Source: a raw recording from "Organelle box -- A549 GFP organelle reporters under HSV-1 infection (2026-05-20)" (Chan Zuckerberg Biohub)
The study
Live A549 human lung adenocarcinoma cells, each well carrying one of eight GFP-tagged organelle markers, were left uninfected or infected with mCherry-tagged herpes simplex virus 1 (HSV-1) at MOI 3 and imaged by spinning-disk confocal. The collection allows organelles to be compared with and without infection.

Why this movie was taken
It is one of 9 uninfected control fields for this marker (well D3); 16 infected fields come from well C3. Four panels show one field: top left, GFP-COG8 (Golgi apparatus), a maximum projection that may not span the cells' whole depth; top right, label-free phase, one plane; bottom left, the virus's mCherry channel, one plane, with no virus added to this well; bottom right, Hoechst (DNA), one plane. Scale is 0.349 µm per pixel. There are only 8 frames, at 0, 3, 6, 9, 12, 15, 18 and 21 h after virus was added to the infected wells, so cells can move, divide or detach unseen between frames. Contrast is fixed, with gamma 0.7, and the brightest parts can saturate. Bleaching, drift and focus are uncorrected. Fields of one well may overlap and are not independent replicates. The field was not chosen for its content and may be uneventful.

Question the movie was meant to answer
Without virus, do the COG8-marked Golgi, the nuclei and the cell layer change over 21 h, and if so how?

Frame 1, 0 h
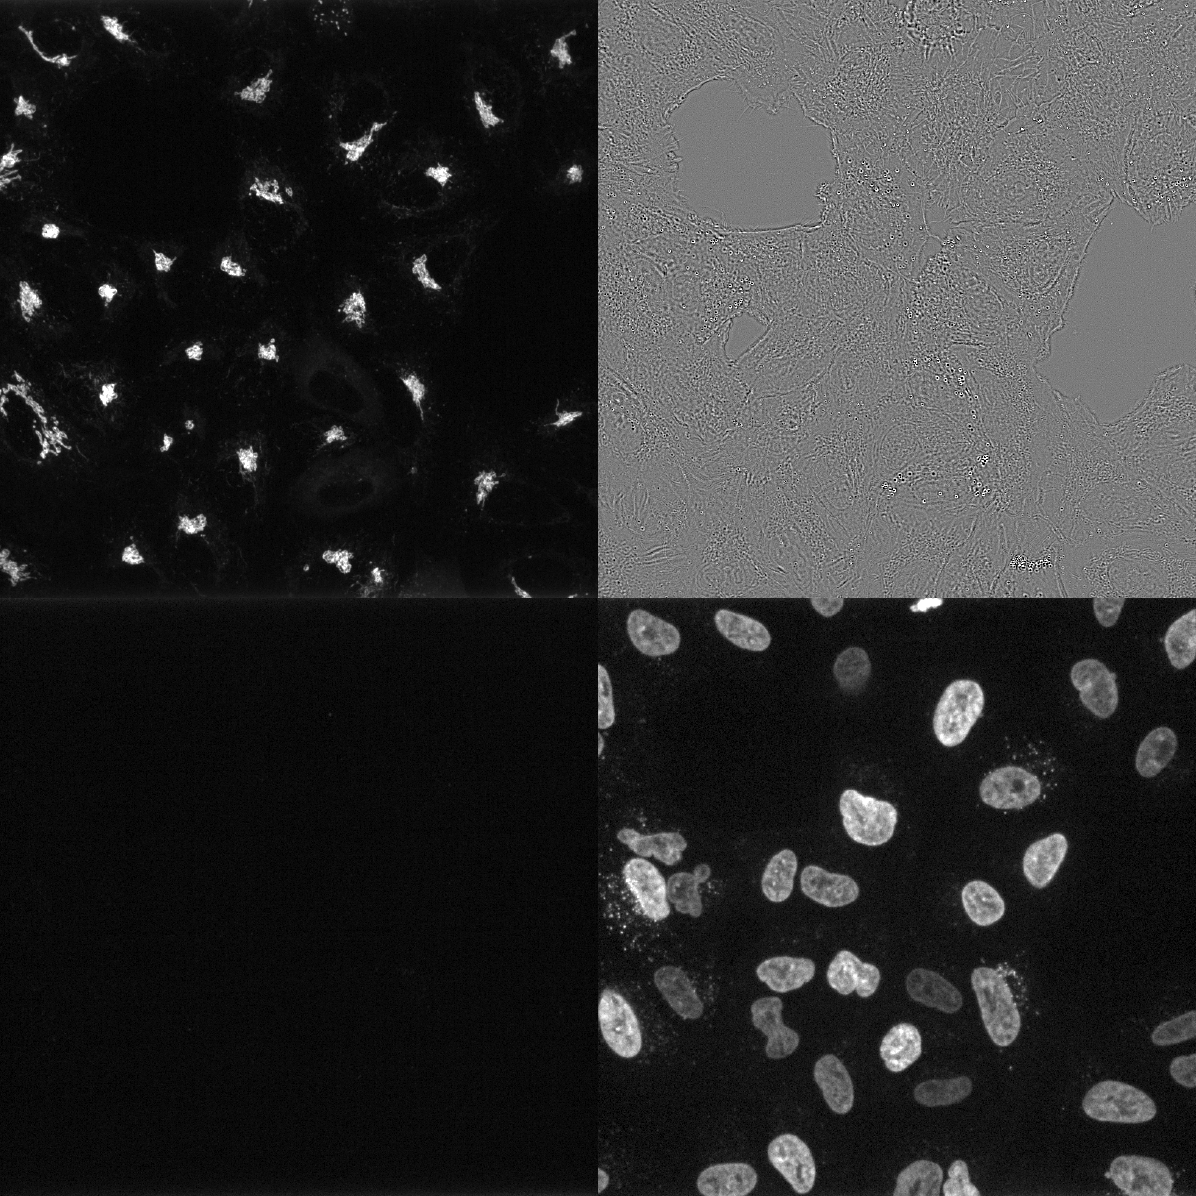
These A549 cells are adherent lung carcinoma cells in a patchy monolayer, and each should keep its Golgi stacks linked into a ribbon that microtubule motors gather beside the nucleus. COG8 belongs to the COG complex, which tethers vesicles returning resident enzymes to earlier cisternae, so GFP-COG8 reports Golgi position and shape. HSV-1 is known to disperse the Golgi; this virus-free well tests how much the organelle, nuclei and layer change on their own.

At 0 h most cells look like healthy interphase cells. Most have one compact, juxtanuclear COG8 mass, while a cell at the left edge stretches its ribbon around a large nucleus. Two neighbours show only faint cytoplasmic haze, so their COG8 is probably weakly expressed or not Golgi-bound. Nuclei are mostly smooth ovals with textured chromatin; several are lobed or pinched, a shape common in cancer lines. At the top edge, a rounded cell with a dense DNA bar has only scattered COG8 puncta, probably mitotic Golgi disassembly, though a dying cell is possible. Hoechst dots around some nuclei may be dye in lysosomes or extranuclear DNA. Flattened cells border open gaps, leaving room to spread. The mCherry channel is essentially dark, as expected without virus.

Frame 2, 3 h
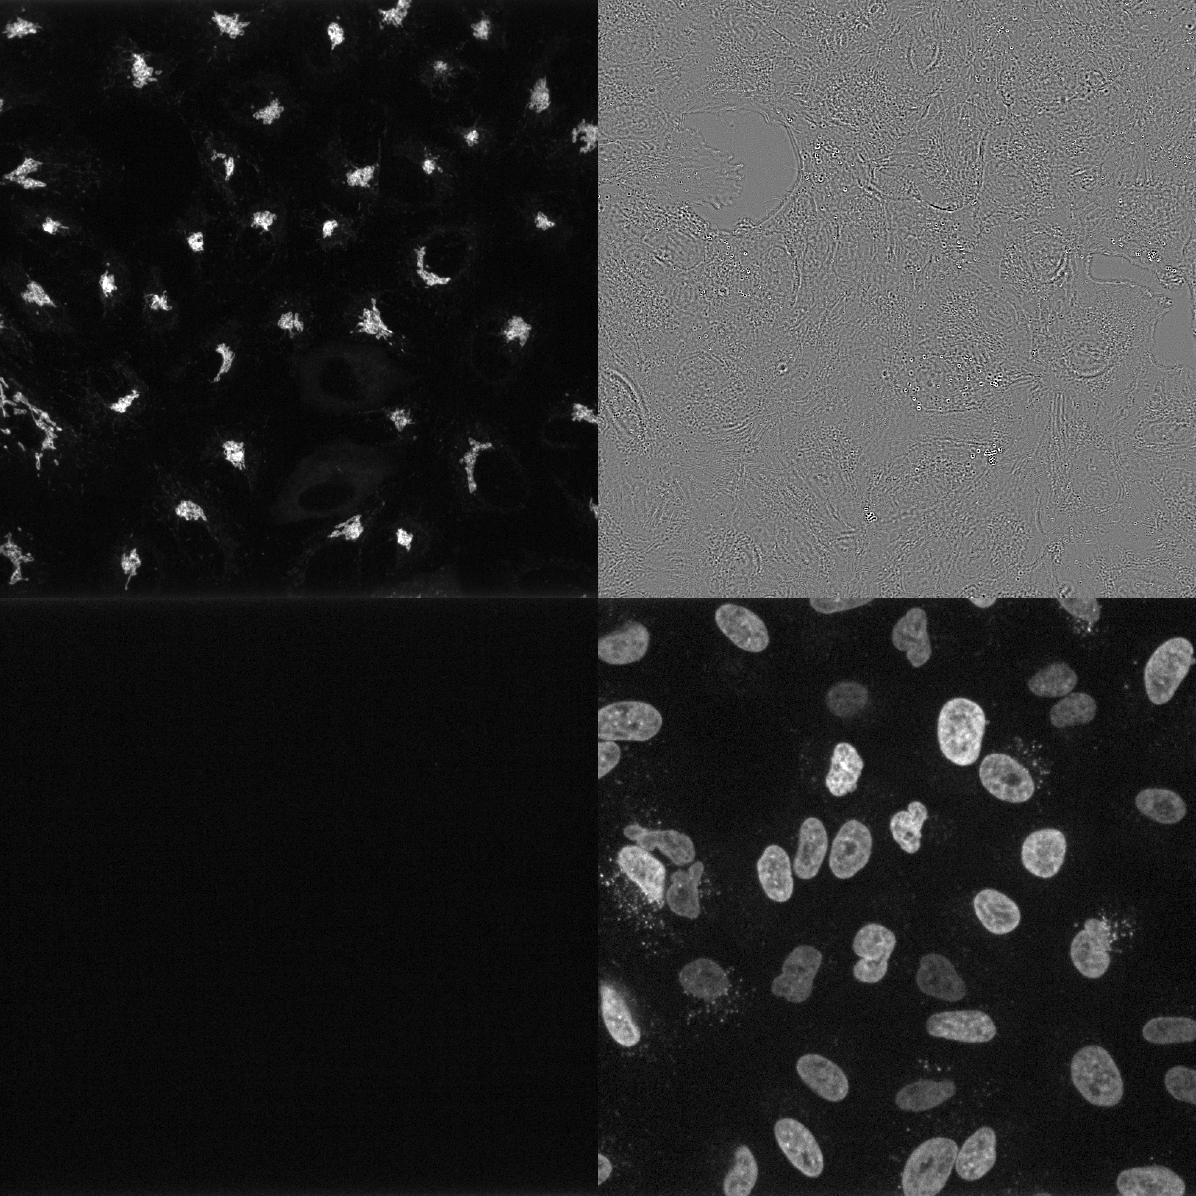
The cells are closing the gaps in the layer, mainly by spreading and crawling into open space. One pushes a broad, ruffled lamellipodium into the upper opening, the large opening at the right is reduced to small remnants, and a small slit has sealed. One dot-bearing cell moved its nucleus roughly 40 µm toward the right gap. Its Hoechst dots travelled with its nucleus and stayed beside its COG8 mass, which favours dye in perinuclear lysosomes over debris.

Division probably helps too. Near the centre, one large bright nucleus is replaced by two smaller, bright, convoluted nuclei, each with a compact Golgi nearby; a dim pair at upper right may be another set of sisters. Both divisions are inferred, and the fate of the rounded top-edge cell is unclear.

Most Golgi remain single juxtanuclear masses. Some curve around the nucleus, and the left-edge ribbon stays extended, so Golgi shape varies without infection. The two hazy cells still lack a marked Golgi, and mCherry remains dark.

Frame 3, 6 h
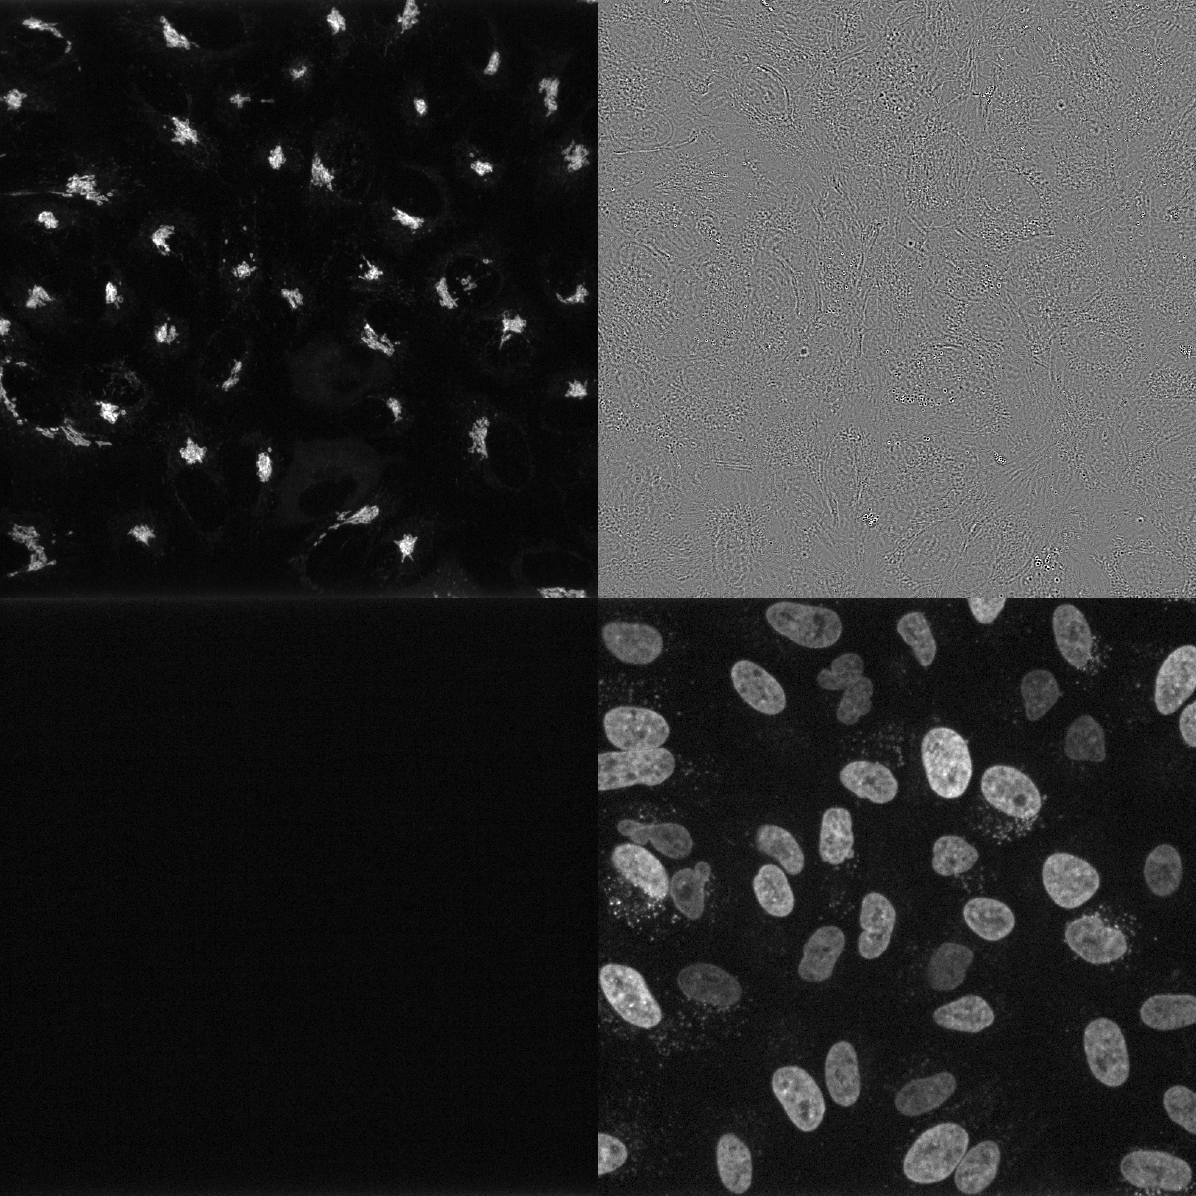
The layer has now closed: spreading and migrating cells have covered the remaining openings, and phase contrast shows no clear free edge.

The proposed daughters near the centre look more like early G1 cells. The one that can be followed best has lost its bright, convoluted chromatin for a smoother, dimmer nucleus; its sister's path is ambiguous among crowded neighbours. The dim upper-right pair has separated, each with a small Golgi. Another division is likely above the centre, where a single dim nucleus gave way to two touching, lobed ones, flanked by two small COG8 bodies, probably Golgi reassembling.

The Golgi is moving as well as changing shape. In one cell right of centre, the COG8 mass and Hoechst dots shifted together around the nucleus, probably following the microtubule-organizing centre and supporting dye in lysosomes. The left-edge ribbon has moved from the inner flank of its nucleus to the outer and lower sides, with strands trailing beyond it, and a few others extend thin strands, but most remain compact. mCherry stays dark.

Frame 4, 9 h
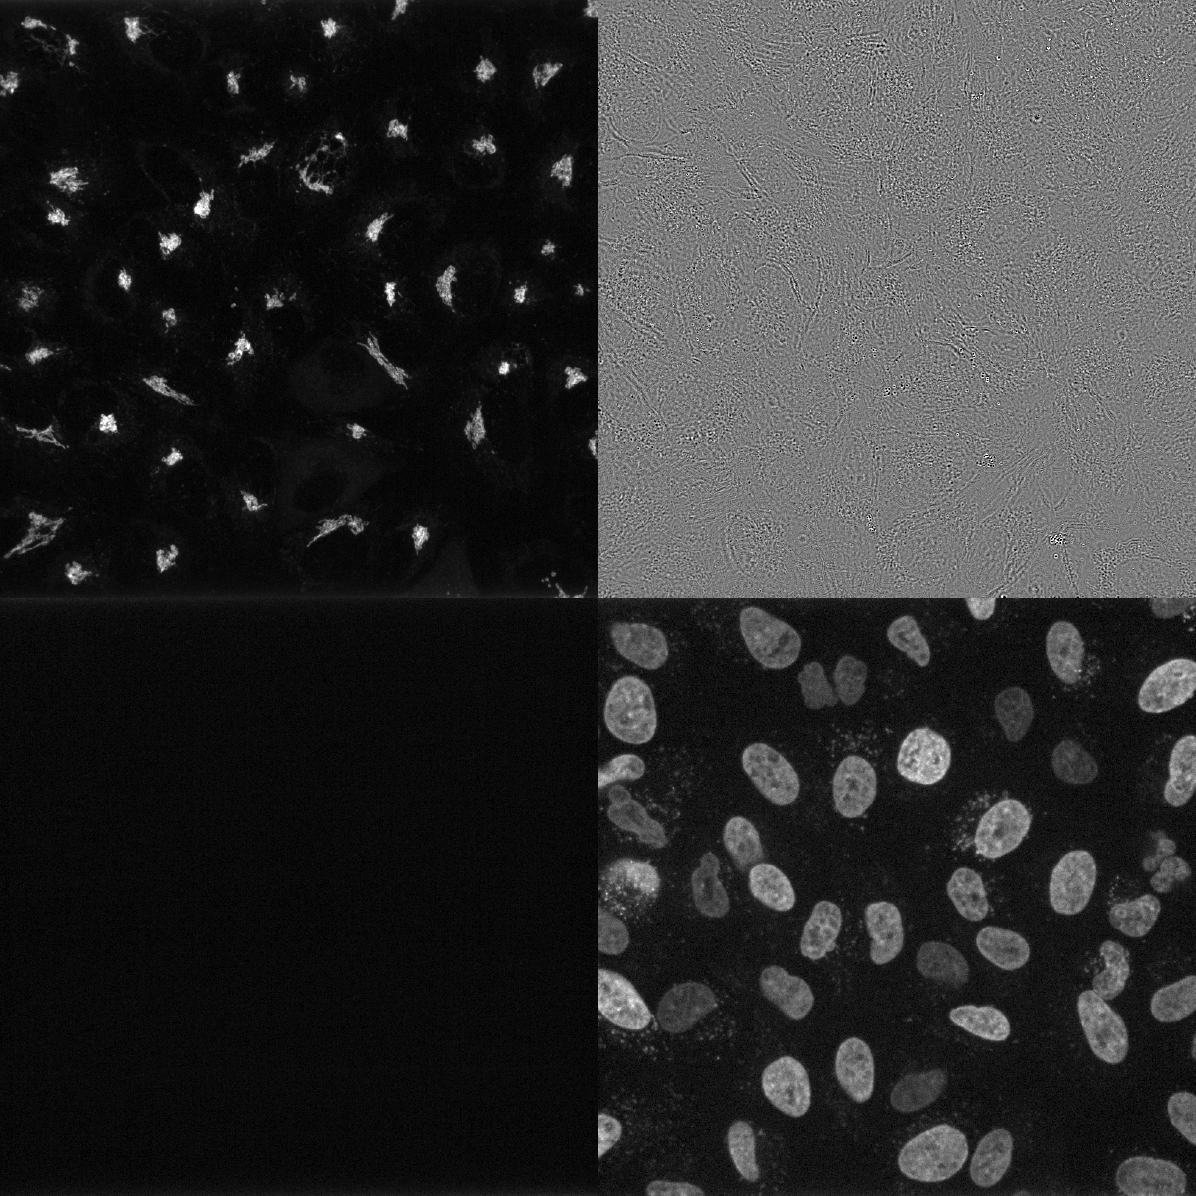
A cell above the centre is probably preparing to divide. Its large, bright nucleus has rounded up and its chromatin is now coarser and brighter, as in late G2 or early prophase. Its compact COG8 mass has opened into a lacy net spread around or over the nucleus. In other mammalian cells the Golgi ribbon unlinks in G2, before mitotic breakdown, and that unlinking is required for mitotic entry [PMC9263219]. So a dispersed Golgi can arise here without virus. In the top-left corner, another Golgi spreads fine strands over a nucleus whose chromatin has not coarsened, so a net alone does not prove late G2.

The touching pair above the centre now shows a gap. One compact COG8 body lies between the two nuclei and the other lies some way beyond one of them; two separate bodies still fit two daughters. Near the right edge, a dim oval nucleus has given way to clustered lobes flanked by two small COG8 bodies. This is probably another recent division with uneven nuclear reassembly, though nuclear fragmentation in a dying cell remains possible.

Only a short band of the left-edge ribbon is still in view. The nucleus now meets the field edge, so the rest may be hidden rather than retracted. Other Golgi have lengthened into strands, most remain compact, and mCherry stays dark.

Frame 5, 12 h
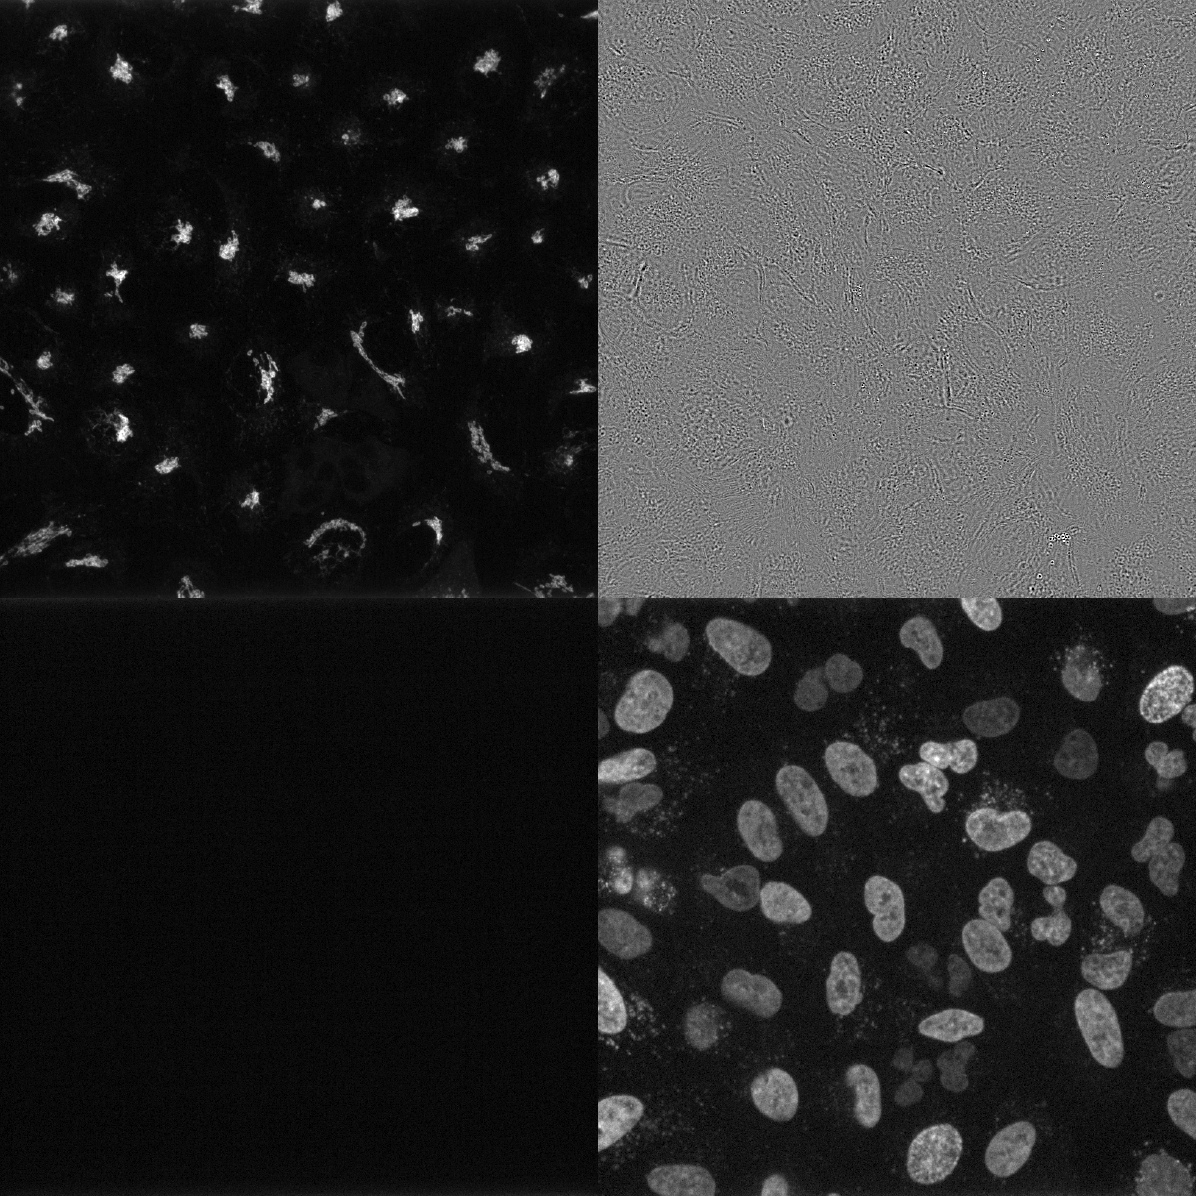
The cell preparing to divide has done so. Its bright, rounded nucleus has given way to two bright, lobed nuclei, and its lacy Golgi has re-formed as two small COG8 bodies on their outer sides. Golgi dispersal was therefore temporary here, fitting cell-cycle unlinking.

The closed layer is still proliferating. Right of centre, one large nucleus with a crescent Golgi appears to have become two, each with a smaller Golgi nearby. The two hazy cells probably divided as well: each dim nucleus has been replaced by paired or clustered small lobes, though nuclear fragmentation is possible. Their descendants still show haze without a marked Golgi. The clustered nuclei near the right edge have consolidated into two, favouring division over death.

Near the bottom, another nucleus has coarser chromatin while its Golgi opens into an arc and net, perhaps late G2. Elsewhere some ribbons lengthen, but most stay compact; mCherry remains dark.

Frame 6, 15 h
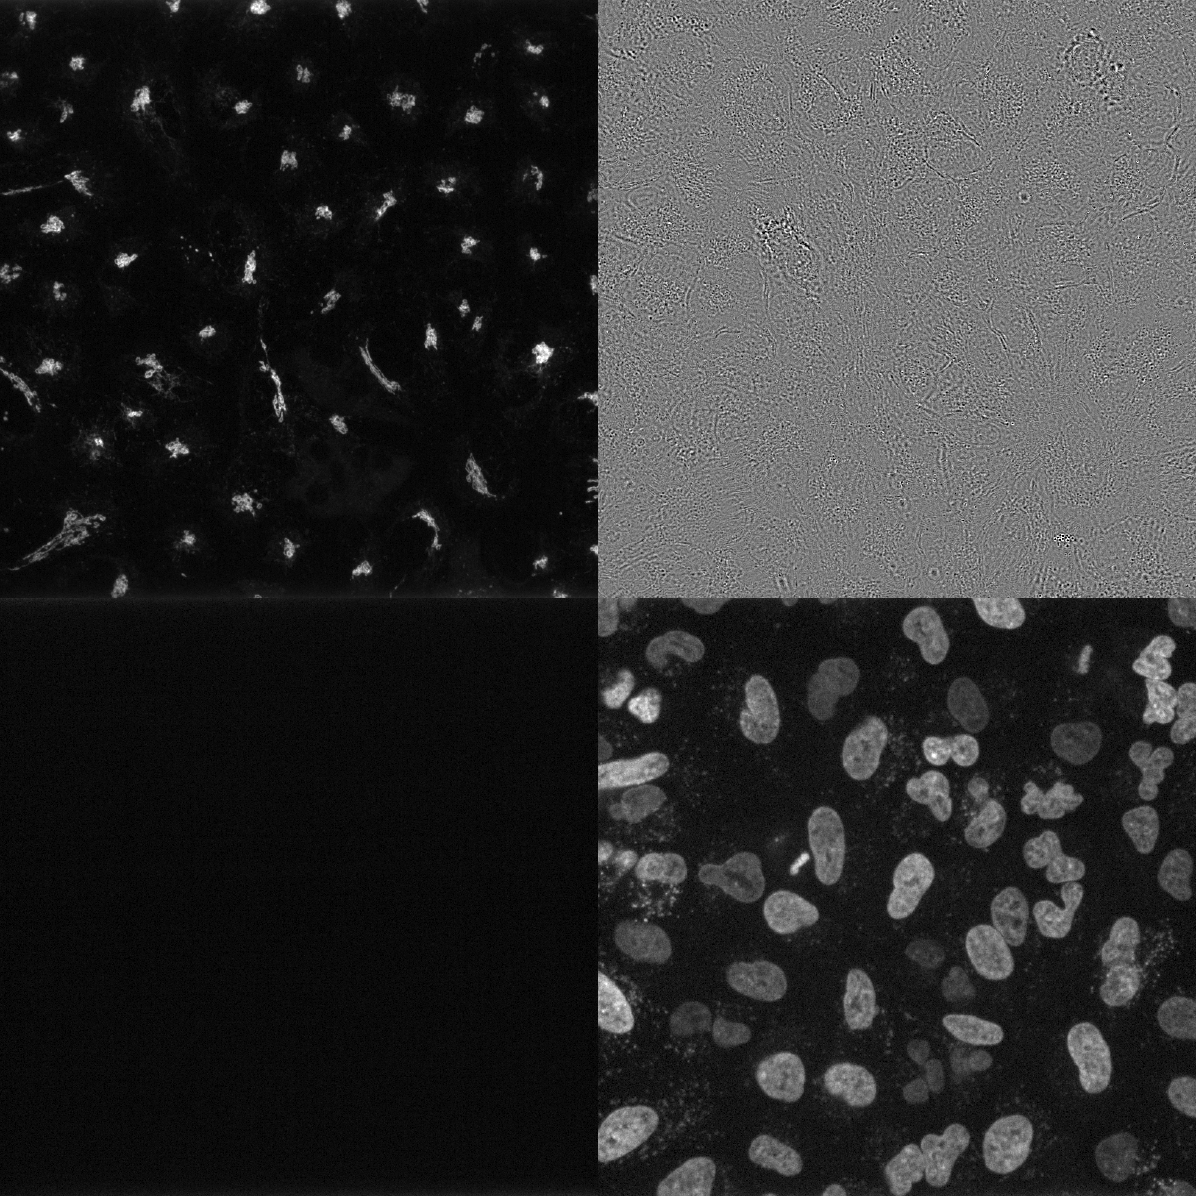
Mitosis is now caught directly. Two cells, one left of centre and one near the upper right, have condensed their DNA into narrow bars that look like metaphase plates seen edge-on, and phase contrast shows each cell's coarse outline. Their compact Golgi masses have given way to scattered COG8 puncta, as expected when the mitotic Golgi vesiculates. The upper-right cell occupies the place where a bright Golgi sat beside a dotted nucleus at 12 h, so breakdown took under 3 h.

The suspected late-G2 cell near the bottom has become two lobed nuclei with compact Golgi on their outer sides. The coarse-textured, lacy-Golgi nucleus at the far upper right has also become two lobed nuclei with small Golgi bodies, so net-like opening again preceded division. At lower left, a dim nucleus with a half-opened Golgi at 12 h has likewise given way to two, and at upper left a large nucleus is replaced by two small bright ones.

The upper hazy cell now has two separate, fairly smooth nuclei, which supports division. The lower one's nuclei remain clustered in small lobes, so their reassembly may be slow or uneven. One ribbon near the centre has stretched into a long strand, though most Golgi stay compact. mCherry remains dark.

